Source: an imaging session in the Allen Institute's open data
# Small shifts of gaze switch many picture-selective cells on and off in deep visual cortex

Deep in the primary visual cortex of one mouse, a group of excitatory cells answered the same photograph strongly for several seconds, fell silent together, and then came back together. The picture had not changed. The eye had moved by roughly five degrees. Two thirds of the cells with a clear favourite picture depended on the direction of gaze, and gaze predicted their flash-to-flash variation far better than running speed or pupil size did.

This mouse made the effect unusually easy to see. It held its eye almost still early in its work for water, and moved it more and more as the hour went on. It also ran for most of the hour, so its brief halts exposed a second influence on the circuit. Stopping lowered activity when pictures were on the screen and raised it when the screen was blank.

## The circuit and the experiment

The cells lay 375 micrometres below the surface of primary visual cortex (V1). That is nominally upper layer 5, a main output layer, although layer 4 cells may be included. Excitatory neurons carried the slow calcium indicator GCaMP6s, which brightens when a cell fires, and were imaged 31 times a second with a two-photon microscope. The account rests on 275 cells, leaving aside 29 outlines that were likely duplicates or lay at the edge of the field.

The mouse, a four-month-old male, performed the Allen Institute's change-detection task with its head fixed above a running wheel. One of eight natural pictures flashed for a quarter of a second every three quarters of a second, and licking when the picture changed earned water. Occasionally a flash was omitted. The mouse had been trained on other pictures and had met these in three earlier sessions, so they were recent acquaintances. Five minutes of grey screen came before and after the hour-long task, and a short film played ten times at the end.

Two signals appear below. One comes from cell bodies. The other comes from the neuropil, the surrounding mesh of axons and dendrites, which pools the activity of many excitatory neurons. The neuropil brightened within about a tenth of a second of each flash and did not when a flash was omitted, confirming the timing. Its glow was strong enough to make nearly every cell look visually driven, so cell responses are given with it removed. Sizes are percentages of resting brightness. Gaze angles rest on a nominal calibration, and the true angles could be appreciably larger.

## A few cells carry each picture

About half the cells, 135 of 275, were clearly tuned: they told the pictures apart beyond chance, and their best picture raised brightness at least 5% more than a typical picture did. For the median tuned cell that margin was 14%, and its second-best picture gave only 38% as much response as its best. Each picture recruited 17 to 37 cells, or 6 to 13% of the population. The strongest 14 cells supplied 55 to 67% of the signal specific to a picture. Close neighbours were hardly more likely to share a favourite than distant cells.

Large calcium events, probably bursts or runs of spikes, were rare. The median cell produced 0.6 a minute, and the busiest tenth of the cells produced a third of them. A typical event raised brightness by 42% and lasted about 1.7 seconds at half height. Even so, the population's response to a single flash identified the picture 97% of the time on held-out trials, where guessing gives 12.5%.

The remaining cells were not blind. Of the 140 without a clear favourite, about seven in ten told the pictures apart weakly, and 123 responded repeatably to the film. The likely explanation is that each cell needs a particular pattern in a small part of the visual field, which eight still pictures seldom supply. Visibility also matters: 63% of cells counted as tuned in the brighter half of the field, against 36% in the dimmer half.

## Gaze selects which of those cells respond

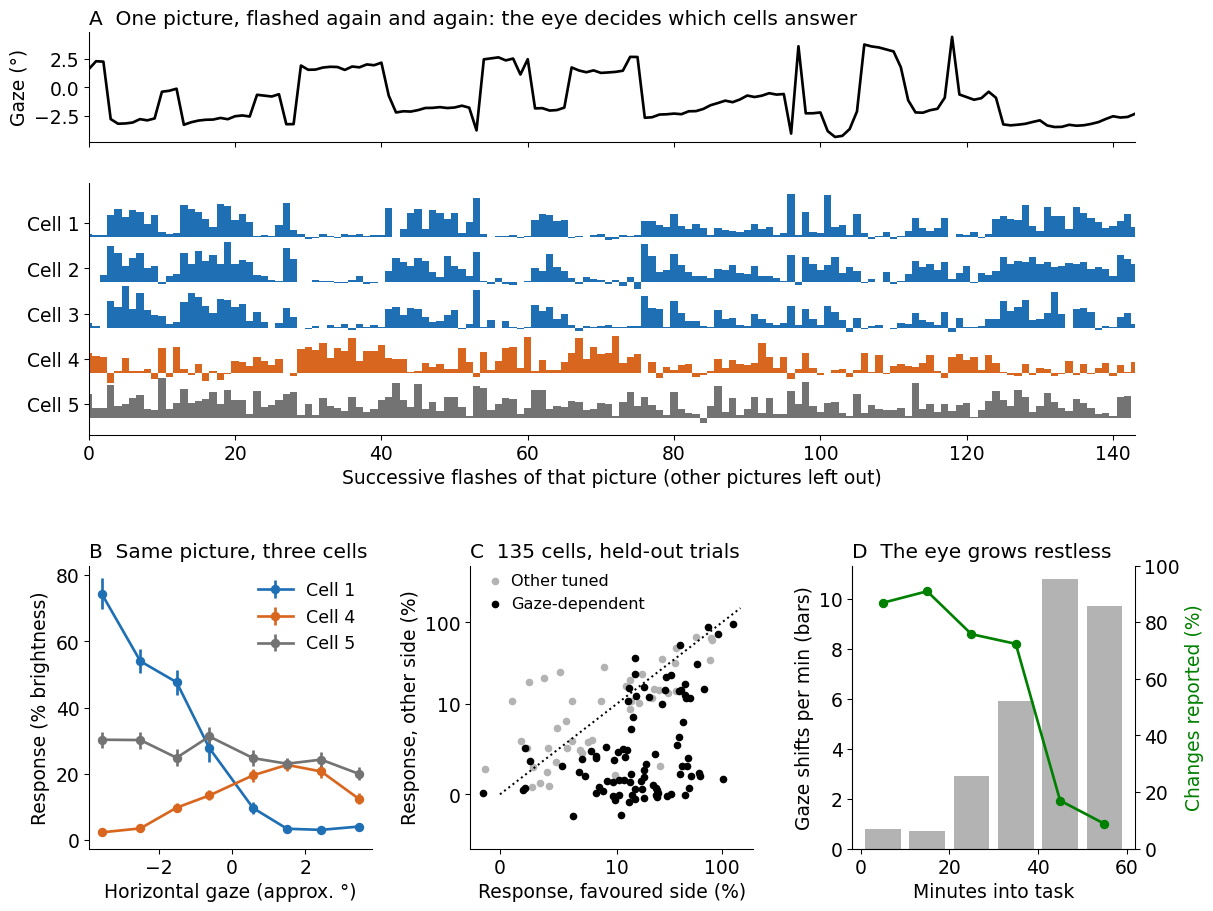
Panel A follows five chosen cells through successive flashes of one picture. Three respond when the eye points one way, a fourth responds when it points the other way, and the fifth hardly cares. The switch takes place from one flash to the next.

Horizontal gaze affected 89 of the 135 tuned cells, beyond what running, pupil size and slow change over the hour could explain. In the second half of the task, the two outer thirds of the eye's range lay about five degrees apart. Moving from a cell's favoured side to the other halved the average response of all tuned cells, from 23% to 11%, on trials not used to choose the side (panel C). Seventy-three cells lost more than half their response, and many lost essentially all of it. Gaze predicted more than a tenth of the flash-to-flash variance in 46 cells. Pupil size did so in three, and running in three, although the mouse seldom stood still.

A general change in arousal cannot easily produce this pattern. Fifty-three cells favoured one side and 36 the other, and cells with opposite preferences could share the same picture. The favoured side was the same in 85 of the 89 cells with the neuropil glow left in. Nor did the cells simply report eye position. Their side preferences did not carry over to the grey screen, and the favoured gaze added less than one percentage point to their responses to other pictures.

The probable mechanism is simple. A V1 cell's receptive field, the patch of the scene it responds to, moves with the eye. A small rotation slides an edge into or out of it, and the firing threshold sharpens that change into something like a switch. Cells sharing a picture shared a side in only 55% of pairs, against 50% by chance, so they were probably not all looking at one feature. Receptive fields were not mapped here, so this remains an inference.

The population tolerated gaze better than its members did. A readout fitted at one gaze position named the picture on nearly all new flashes at that position, and on 80 to 84% at the opposite one.

## A restless eye makes cells fluctuate together or in opposition

In the first twenty minutes the mouse reported 73 of 82 changes and shifted its gaze less than once a minute. In the last twenty it reported 14 of 110 and shifted its gaze about ten times a minute (panel D above). The restlessness began in the middle of the hour, while it still reported three changes in four. Signs of late drowsiness were mixed. Its eyelids had narrowed by a tenth, but its pupil was 14% wider, and it still averaged 25 centimetres a second on the wheel, down from 39. Satiety is a plausible reason for giving up, since it drank about a millilitre.

These eye movements tied some cells together and set others against each other. Pairs that shared a picture and a favoured side had a correlation of 0.20 in their flash-to-flash fluctuations. Accounting for gaze reduced it to 0.11, whereas accounting for running and pupil size left it at 0.19. Pairs that favoured opposite sides went from slightly opposed, at −0.05, to slightly allied, at 0.04. The two effects cancelled: over all pairs sharing a picture, the correlation was 0.07 before allowing for gaze and 0.08 after. A shared, moving input therefore shaped which cells looked like a jointly firing assembly, without raising the average correlation. A preprint on marmoset V1 reports a larger effect, with small eye movements explaining nearly all shared variability there (Ressmeyer and colleagues, 2026).

The cells kept representing the pictures after the mouse stopped answering. They identified the new picture on 98% of reported changes and 98% of missed ones. The neuropil response was somewhat larger on reported changes, 9.9% against 7.6%, and most of that gap survived allowance for picture, prior running and time. It could reflect attention, or the act of braking. Either way, the late failures seem to arise mainly beyond this circuit's description of the picture.

## Stopping weakens responses to pictures but raises activity on a blank screen

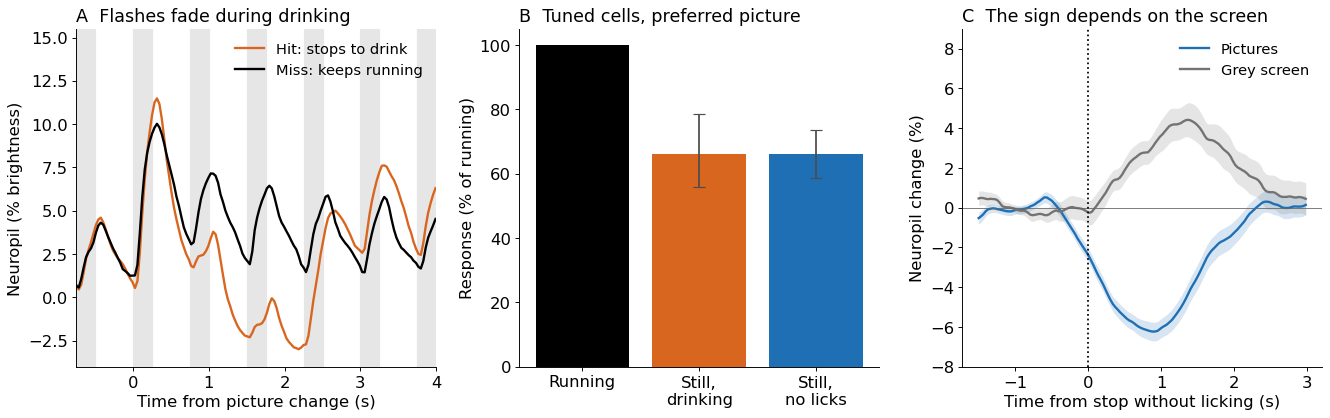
The mouse was moving during 86% of flashes. When it detected a change, it halted about a quarter of a second after the picture appeared and stood for about two seconds to drink. The next two flashes were much weaker in the neuropil (panel A). They raised it by 1.3%, against 3.8% for the same flashes after a miss when the mouse ran on. Tuned cells gave about two thirds of their usual running response (panel B).

Reward and licking were not required. When the mouse paused without licking, mostly late in the task, tuned cells gave 66% of their running response at a similar time and gaze (95% interval 59 to 74%), and 115 of the 135 were weakened. The neuropil's flash response fell below 1%. Speed mattered little once the mouse was under way: cell responses were 85% of the running average at 5 to 20 centimetres a second, and 97 to 106% at all higher speeds.

On the grey screen the effect reversed (panel C). A stop lowered the neuropil by 5.9% during the task but raised it by 3.9% on grey, where 27 of 30 stops gave an increase. Cell bodies changed in the same directions. The reversal held for stops without a gaze shift, and when only the last ten minutes of the task were compared with the grey period that followed. Movement of the brain or a change in blood flow would be expected to act the same way on either screen. The eyelids narrowed by 2 to 3% during unrewarded pauses, but not during drinking. The pupil shrank by 3 to 4% in both, so stopping cannot be separated from a dip in arousal.

Running thus seems to quieten this circuit's background while strengthening its response to pictures. Other work shows that the effect of locomotion on V1 depends on visual context (Pakan and colleagues, 2016). Axons that release acetylcholine in V1 signal whether a mouse is moving more than how fast, and stimulating them enhances layer 5 responses (Yogesh and Keller, 2024). That fits the nearly step-like dependence here, but acetylcholine is a guess for this session. The grey-screen result also rests on a single five-minute period.

## A gap partly imitates a new picture, and a gaze shift adds its own burst

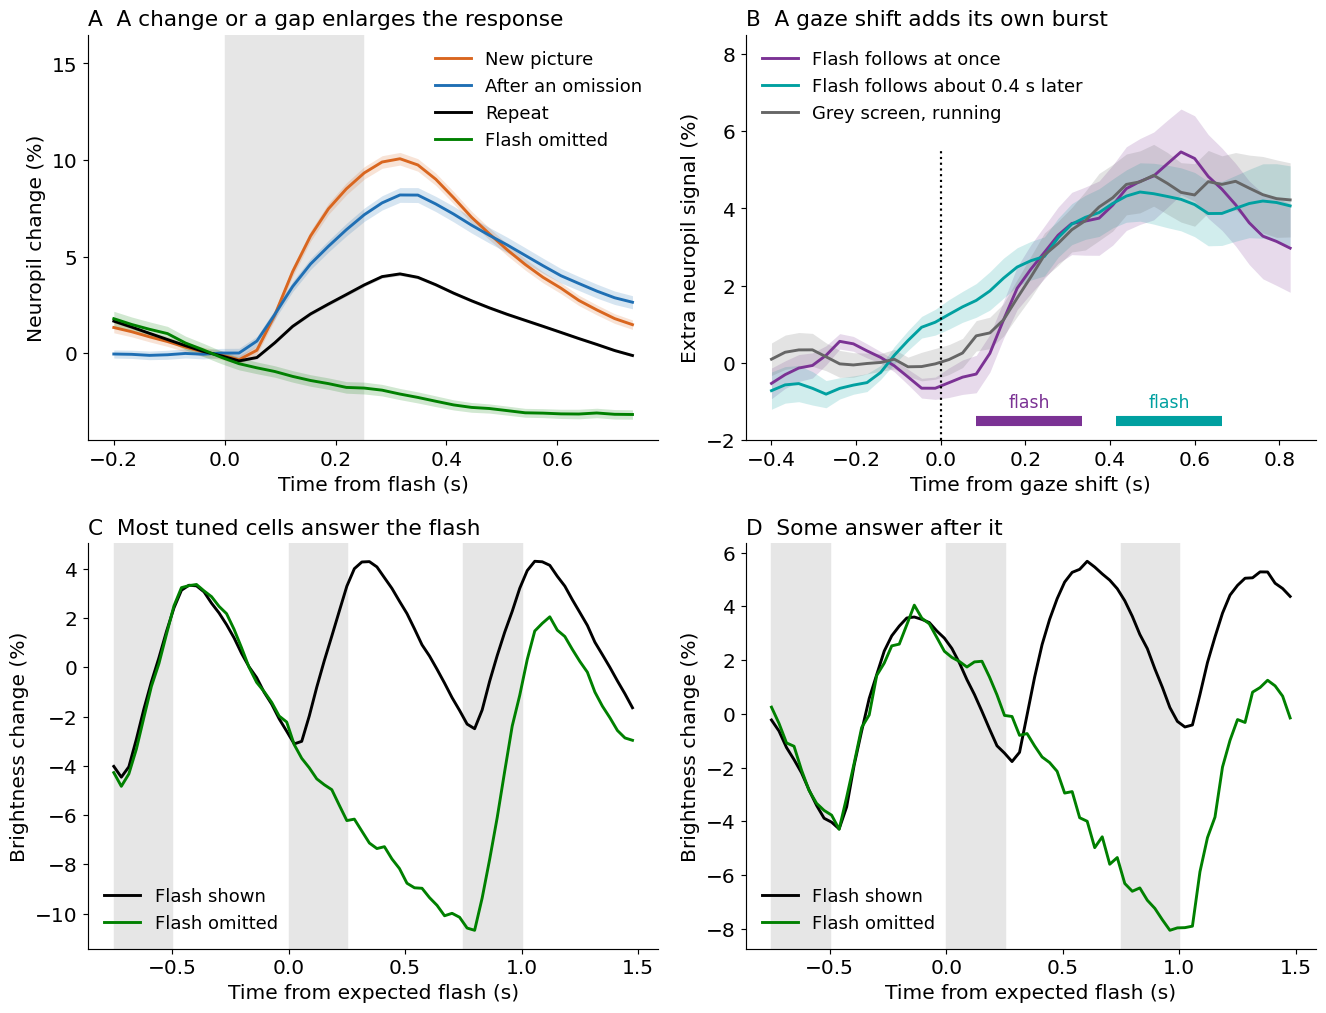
While the mouse ran, a repeated picture raised the neuropil by 3.8% and a new picture raised it by 9.6% (panel A). Allowing for the fading glow of the previous flash, the new picture was twice as effective. Responsive cell bodies showed a smaller advantage, about one and a half times, and differed consistently among themselves. Of 98 cells that responded during the flash, 17 more than doubled their response at a change, while 35 responded no more than to a repeat.

An unchanged picture could also evoke a large response. After an omitted flash it raised the neuropil by 7.1%, partly because there was no fading glow to climb against. Allowing for that, it was 1.6 times as effective as a repeat in the neuropil, and 1.3 times in cell bodies.

Adaptation of the inputs would explain both cases. On this view, repetition tires the synapses that a picture uses. A gap lets them recover, and a new picture engages fresh ones. A model built on such synapses predicts that mice will lick after an omission and not during it (Hu and colleagues, 2021). While engaged, this mouse did just that. It licked at none of 74 omissions, at 31 of 87 flashes following one, and at 10% of ordinary repeats. A large response did not simply trigger a lick, however. After omissions, the neuropil response was no larger when the mouse licked than when it did not, 6.8% against 7.1%.

The neuropil also rose by 7.3% at flashes that came within half a second of a gaze shift, but mostly for other reasons. Three quarters of gaze shifts came as the mouse sped up, often from a halt, and running accounted for about two fifths of the excess. The rest was a burst of about 4% that kept time with the eye movement and not with the picture (panel B). When the flash came 0.4 seconds after the shift, the burst had already risen during the blank, and the flash itself gained little or nothing. On the grey screen, 17 gaze shifts made while the mouse was already running raised the neuropil by 4.3% with no picture at all.

V1 is known to receive a non-visual signal about rapid eye movements from the pulvinar, a part of the thalamus (Miura and Scanziani, 2022). That is a plausible source of the burst, although the edges of the screen also move across the retina. Whether its own eye movements fooled the mouse is unresolved, with four licks in 25 opportunities.

## Some cells answer after the picture has gone

Most tuned cells were driven while the picture was on. In the 98 clear cases, estimated firing peaked a median of 0.18 seconds after onset. Another 22, one tuned cell in six, peaked at about 0.4 seconds, when the screen was grey again. Brightness lagged behind firing, peaking near 0.3 and 0.6 seconds (panels C and D above). These late cells were selective too, responding about four times as much after their favourite picture as after the others.

They were not merely anticipating the next flash. When a flash was omitted, their late response fell to about a third and their brightness ran down. They may respond to the disappearance of a local feature, or rebound from inhibition that the picture imposes. Either would keep the picture's identity present in the circuit during the blank.

Evidence for outright suppression was thinner. Fourteen cells, 5% of the population, dimmed during flashes compared with omitted flashes. Eight of them were among 26 cells that slowly brightened through an omission, as expected if each flash normally interrupts their firing. These counts are uncertain. None of the 14 dimmed before the neuropil glow was removed, and only three of the 26 clearly brightened. The population as a whole gave no burst of activity to a missing picture.

## Preferences outlast response sizes

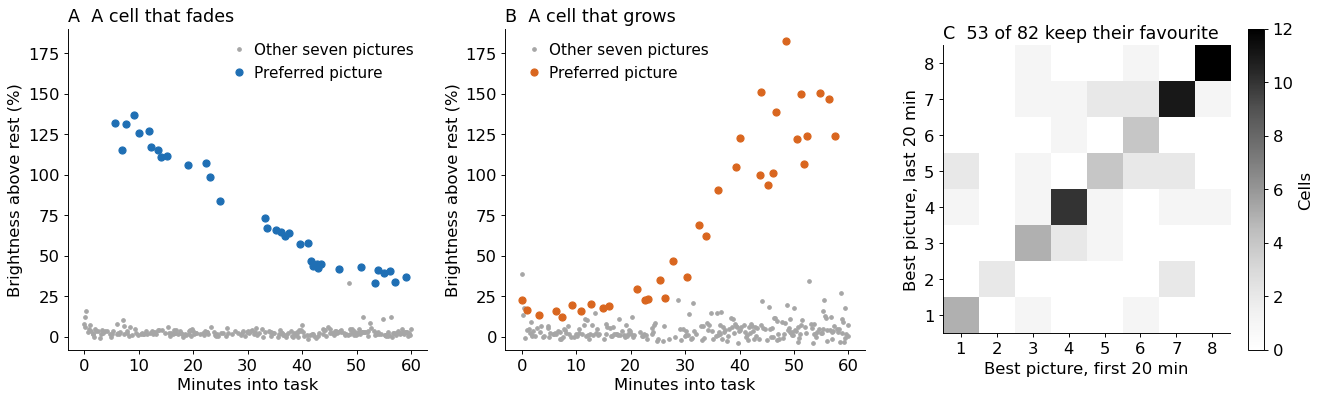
Response sizes changed greatly over the hour. Between the first and last twenty minutes, 61 tuned cells more than doubled their response and 29 fell below half. That is 90 cells, where alternate trials within one period differed that much in only 31 to 36. Some changes were strikingly smooth, and the cell remained loyal to one picture throughout (panels A and B).

Preferences were steadier. Among 82 cells tuned in both periods, 53 kept the same best picture, and in 69 the early favourite remained in the top two. Alternate trials within a period agreed on the best picture in 67 to 71 cells, so some turnover exceeded noise. A readout fitted early still named 84% of late pictures.

Gaze did not explain this slow change, which was just as common when only flashes with central gaze and running were compared. Learning is a tempting explanation, but an optical one is more likely. The tissue slid 43 micrometres sideways under the microscope during the task. Sideways movement can be corrected, but any accompanying movement in depth would bring some cells into focus and take others out. Consistent with this, cells whose responses grew also tended to become brighter at rest relative to their surroundings, although the correlation was modest, at 0.32. The session therefore cannot establish plasticity, and it probably understates how stable the cells are.

## What this session adds

In this one patch of cortex in one mouse, part of a cell's apparent unreliability had a visible cause. The picture determined which cells could respond, the position of the eye selected among them, and locomotion and recent stimulation set the strength of the answer. The eye's behaviour itself changed over the hour in which the mouse gave up the task. A comparison of attentive and inattentive cortex in this animal is therefore also a comparison between a steady retinal image and a wandering one.

